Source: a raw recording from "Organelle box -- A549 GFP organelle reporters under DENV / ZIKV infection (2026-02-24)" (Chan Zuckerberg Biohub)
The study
Live A549 human lung adenocarcinoma cells, each well carrying one GFP-tagged organelle marker, were imaged in 3D every 6 hours on a spinning-disk confocal, either uninfected (two wells) or infected with Dengue or Zika virus. With this marker there are 9 Dengue, 9 Zika and 17 uninfected fields.

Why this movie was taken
It is one field of uninfected control well B4, part of a systematic collection for comparing organelles with and without infection; it was not picked for any event. Left panel: GFP-tagged ATG101, a marker for autophagosome formation sites, as the archive's maximum projection, which may not span the cells' whole depth. Right panel: label-free phase of the same field, one plane. The machine-predicted nucleus and membrane channels are not shown. Scale 0.352 µm per pixel. There are only 4 frames, at 0, 6, 12 and 18 h after the first frame, so cells can move, divide or detach unseen between them. Fluorescence is reduced in size and shown with gamma 0.7 and fixed contrast; the brightest parts can saturate. Bleaching, drift and focus were not corrected. Fields of one well may overlap and are not independent replicates.

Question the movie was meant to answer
In uninfected cells, how is the ATG101 signal distributed, and do it, the cells' shape or the area they cover change over 18 h?

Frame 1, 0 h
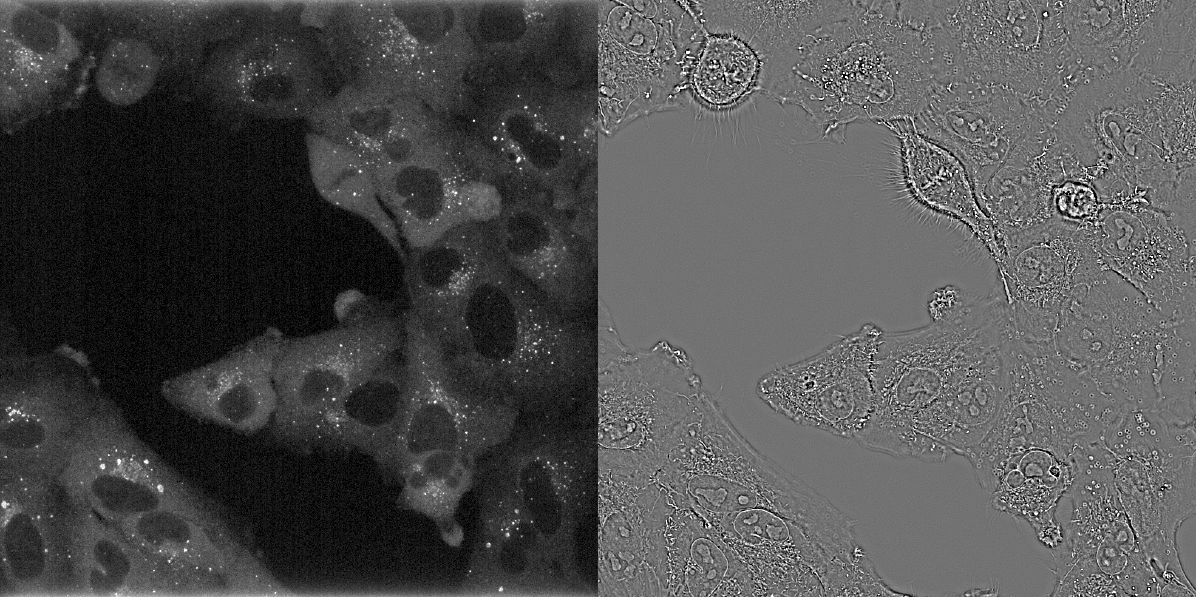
These A549 lung epithelial-type tumour cells carry GFP-tagged ATG101, a subunit of the ULK1 kinase complex with ATG13 and FIP200. In other cells, amino-acid starvation relieves mTORC1 inhibition and draws this complex into puncta close to the ER, where autophagosomes begin (PMC5869855). Without virus, this field asks how much such assembly occurs at baseline, and whether it or the cell layer changes over 18 h.

At the start, ATG101 forms a diffuse cytoplasmic pool and is largely excluded from nuclei, which appear as dark ovals. Most cells also hold puncta, often clustered beside the nucleus, and their number and brightness vary between neighbours. This fits basal autophagy initiation, but one time point cannot show turnover. The largest spots, some ring-like and about 2 µm or more across, may instead be labelled vesicles, aggregates or autofluorescent lysosomes.

The cells form a spread, incomplete sheet around open substrate, which takes up roughly 30% of the field; a wedge-shaped cell tapers into the gap. Two cells at the margin are probably dividing. A spindle-shaped one has no nuclear oval but a dark bar in its ATG101 pool, matched in phase by a row of dense clumps, as expected of a metaphase plate. A rounded one likewise lacks an intact nucleus and holds scattered dense clumps, perhaps an earlier stage. Fine fibres fringe both, probably retraction fibres left by mitotic rounding, and both still contain ATG101 puncta.

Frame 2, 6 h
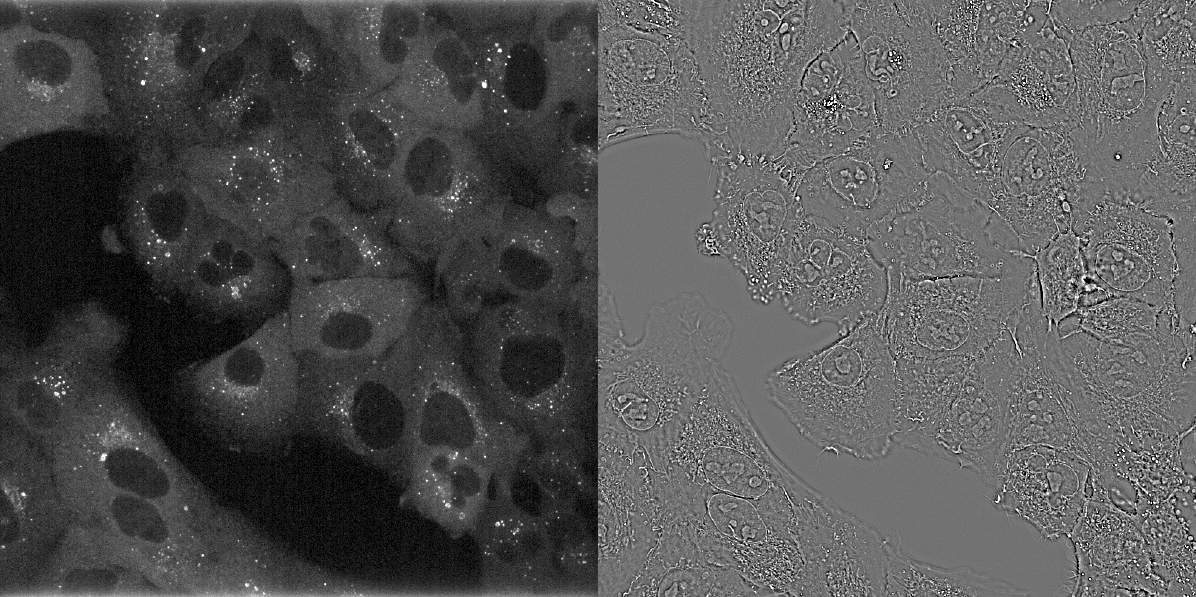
The epithelial sheet has advanced into the open substrate, chiefly from the upper side, where several cells now occupy much of the former gap; bare substrate has roughly halved, to about 15% of the field. Landmark cells lower in the field stay nearly in place, so this is not simple drift. Migration and spreading probably drive the advance. The cell on the opposite bank extends a thin, ruffled lamella, consistent with actin-driven protrusion.

The two probably mitotic cells are no longer recognisable. Six hours is ample for division to finish, so they have most likely divided and respread among the margin cells, though no daughter pair can be assigned. Inside the sheet another cell has drawn in, tethered to its surroundings by taut fibres. The probable wedge cell is broader, and its ATG101 puncta now gather on the opposite side of its nucleus, suggesting reorganised perinuclear membranes or nuclear rotation.

ATG101 keeps its diffuse pool and uneven puncta, with no field-wide shift toward assembly. A few spots in a cell at the upper margin look like small rings about 2 µm across, possibly phagophore-associated sites or labelled vesicles. Beside it lies a spread cell with three nuclear lobes or separate nuclei, perhaps reflecting an earlier division error.

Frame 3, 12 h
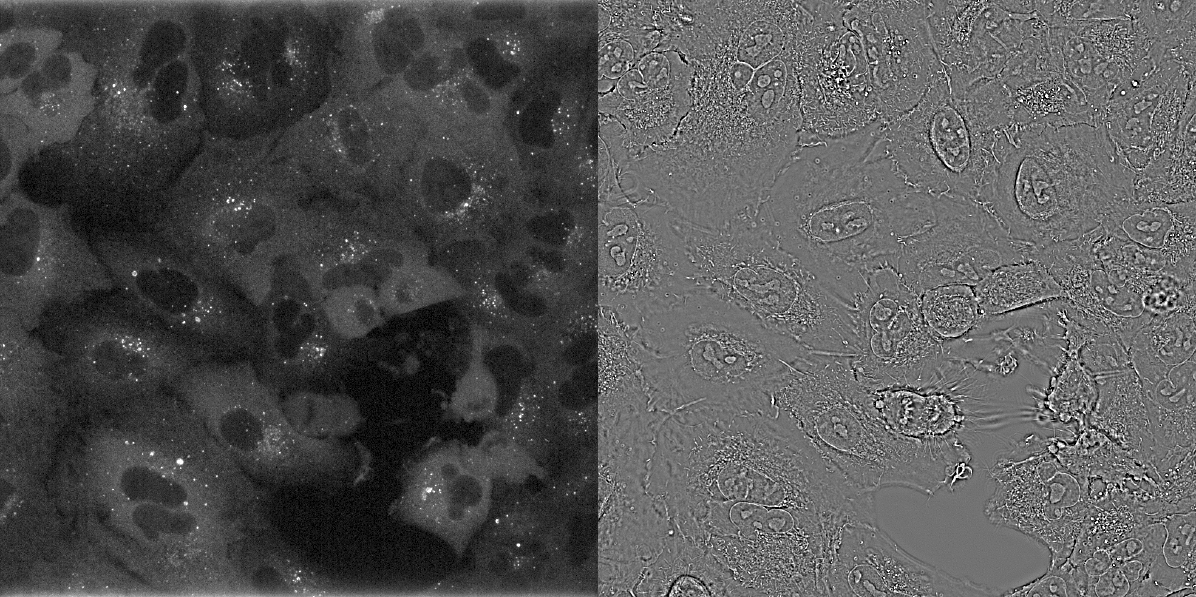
The epithelial sheet closes most of the upper-left gap as margin cells from both banks spread and meet, but it opens again in the centre, where cells had been spread at 6 h. There, several cells have contracted and left fibres across the bare substrate, which still falls to about 4–7% of the field. One rounded cell has two parallel dense bands in phase, about 9 µm apart. A dark bar in its diffuse ATG101 signal coincides with one band and only a faint dip marks the other, as expected if separating anaphase chromosomes exclude ATG101 and the second set lies less squarely across the cell's depth.

Two compact cells beside the opening, beneath an elongated nucleus, have unusually small nuclei, about 7 µm across, so they are probably recent daughters. A further shrunken cell on the far side could be retracting or stressed. Mitotic rounding has therefore probably helped open the gap, though the intervening hours are unseen.

The wedge-shaped cell has probably joined the new bridge. The upper multilobed cell probably survives, with puncta still beside its nuclei, and its probable neighbour has a ring next to the nucleus. If the ring is the same structure, it is long-lived, favouring a labelled vesicle over a phagophore site: in other cells ATG13, of the same complex, stays at one for only about 3 min (PMC7138195).

Most cells keep a diffuse pool and perinuclear puncta, with no field-wide rise. The compact cells' brighter diffuse signal may reflect their thickness.

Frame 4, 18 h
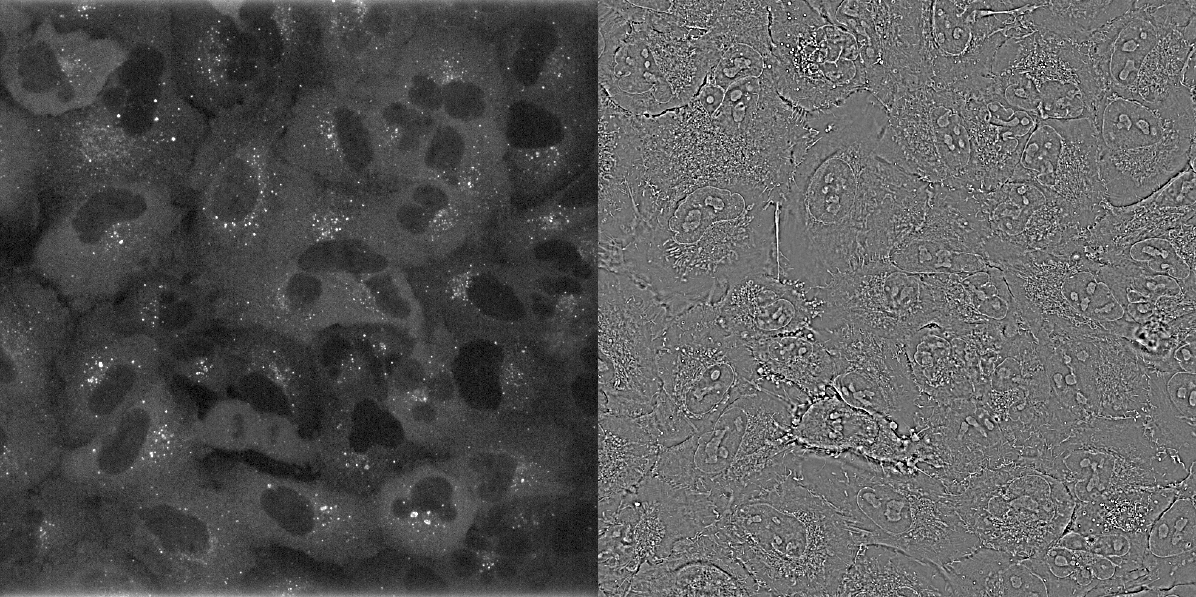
The epithelial sheet has resealed the central gap, leaving almost continuous cytoplasm; only narrow dark clefts remain between cells, and some of these may be floored by thin lamellae. The cells around the gap probably migrated and flattened into it, and division supplied additional cells. The two compact cells have probably respread beneath the same elongated nucleus, and their own nuclei have grown to about 13 µm, as expected of daughters in interphase. Their diffuse ATG101 signal has not dimmed; it stands out less because the cytoplasm around it is now brighter, so their thickness remains an untested explanation.

Lower down, a bright-edged cell shows two parallel dark bars in its ATG101 pool, about 13 µm apart. A column of dense clumps in phase matches one bar; the other is less clear there. Together they suggest late anaphase or telophase. It is probably not the cell dividing at 12 h, since anaphase normally lasts minutes. This cell has few puncta. One group reports that mitosis represses autophagy initiation (PMC7138195), another that phosphorylated ULK1–ATG13 promotes mitotic autophagy (PMC7282624); one cell cannot decide.

The multilobed cell at the lower margin, present since 0 h, keeps large, partly ring-like spots beside its nucleus, again suggesting vesicles or aggregates rather than brief initiation sites. Across 18 h, cell shape and coverage change markedly, while ATG101 keeps its diffuse pool and variable perinuclear puncta without a field-wide rise.

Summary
ATG101 belongs to the ULK1 complex. In other cells, amino-acid starvation gathers this complex into puncta close to the ER, where autophagosomes begin (PMC5869855). In these uninfected A549 cells, ATG101 forms a diffuse cytoplasmic pool, is low in nuclei, and marks puncta that often cluster beside the nucleus. This arrangement persists from 0 to 18 h, consistent with basal autophagy initiation, although autophagic flux cannot be read from it.

The cell layer changes much more. At 0 h it surrounds a broad area of bare substrate, with two rounded or drawn-in, fibre-fringed cells at its edge that are probably in mitosis. By 6 h cells have advanced from the upper side. By 12 h cells from both banks meet, while contracted cells border a new central opening; one of these is probably in anaphase and two are probably recent daughters. By 18 h the layer is nearly continuous, the probable daughters have respread, and another cell is probably finishing chromosome separation. Migration and spreading probably dominate, while division adds cells and transiently rounds them up.

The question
Largely answered for this field. All four frames show diffuse, nucleus-poor ATG101 with uneven, mostly perinuclear puncta and no field-wide rise. Detected puncta number about 17, 15, 13 and 15 per 1,000 µm² of cell-covered area at 0, 6, 12 and 18 h; three other uninfected fields show a similar modest fall from start to end. Spreading, bleaching or focus could cause it, dim puncta are partly missed, and the projection may miss depth. The typical diffuse level stays within about 15%. Bare substrate falls from about 28–33% of the field at 0 h to 13–16%, 4–7% and under 1%. It also shrinks in the other three fields, though none closes as fully. Cells contract most clearly at 12 h and spread most clearly by 18 h. Six-hour gaps hide assembly dynamics and most cell histories, and a few fields from two wells cannot represent all controls.

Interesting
1. Large, sometimes ring-like ATG101 spots, about 2 µm across, appear beside nuclei in all four frames. In other cells ATG13 stays at a forming site for only about 3 min (PMC7138195). The spots could be labelled vesicles, aggregates or autofluorescent lysosomes; confidence is low that the same structures persist. Imaging every minute, with FIP200, LC3 and LAMP1 markers and untagged controls, would separate these.

2. Lobed or clustered nuclei recur, including in a cell at the lower margin recognisable from 0 to 18 h and another at the upper margin at 6 h and probably 12 h. Confidence is moderate that nuclei are abnormal, but low about the cause: failed division, chromosome missegregation or overlapping cells. DNA and membrane labels with lineage imaging would test this.

3. The two probable early mitotic cells at 0 h keep puncta at about the field's density, whereas the probable anaphase cells at 12 and 18 h have fewer. Published work disagrees: one group finds autophagy initiation repressed in mitosis (PMC7138195), another finds mitotic ULK1–ATG13 phosphorylation promotes autophagy (PMC7282624). Four unlabelled, thicker cells cannot decide, and the spots at 0 h may be left over from interphase or not be initiation sites. A histone marker with 3D puncta counts through division, normalised for volume and expression, would test it.

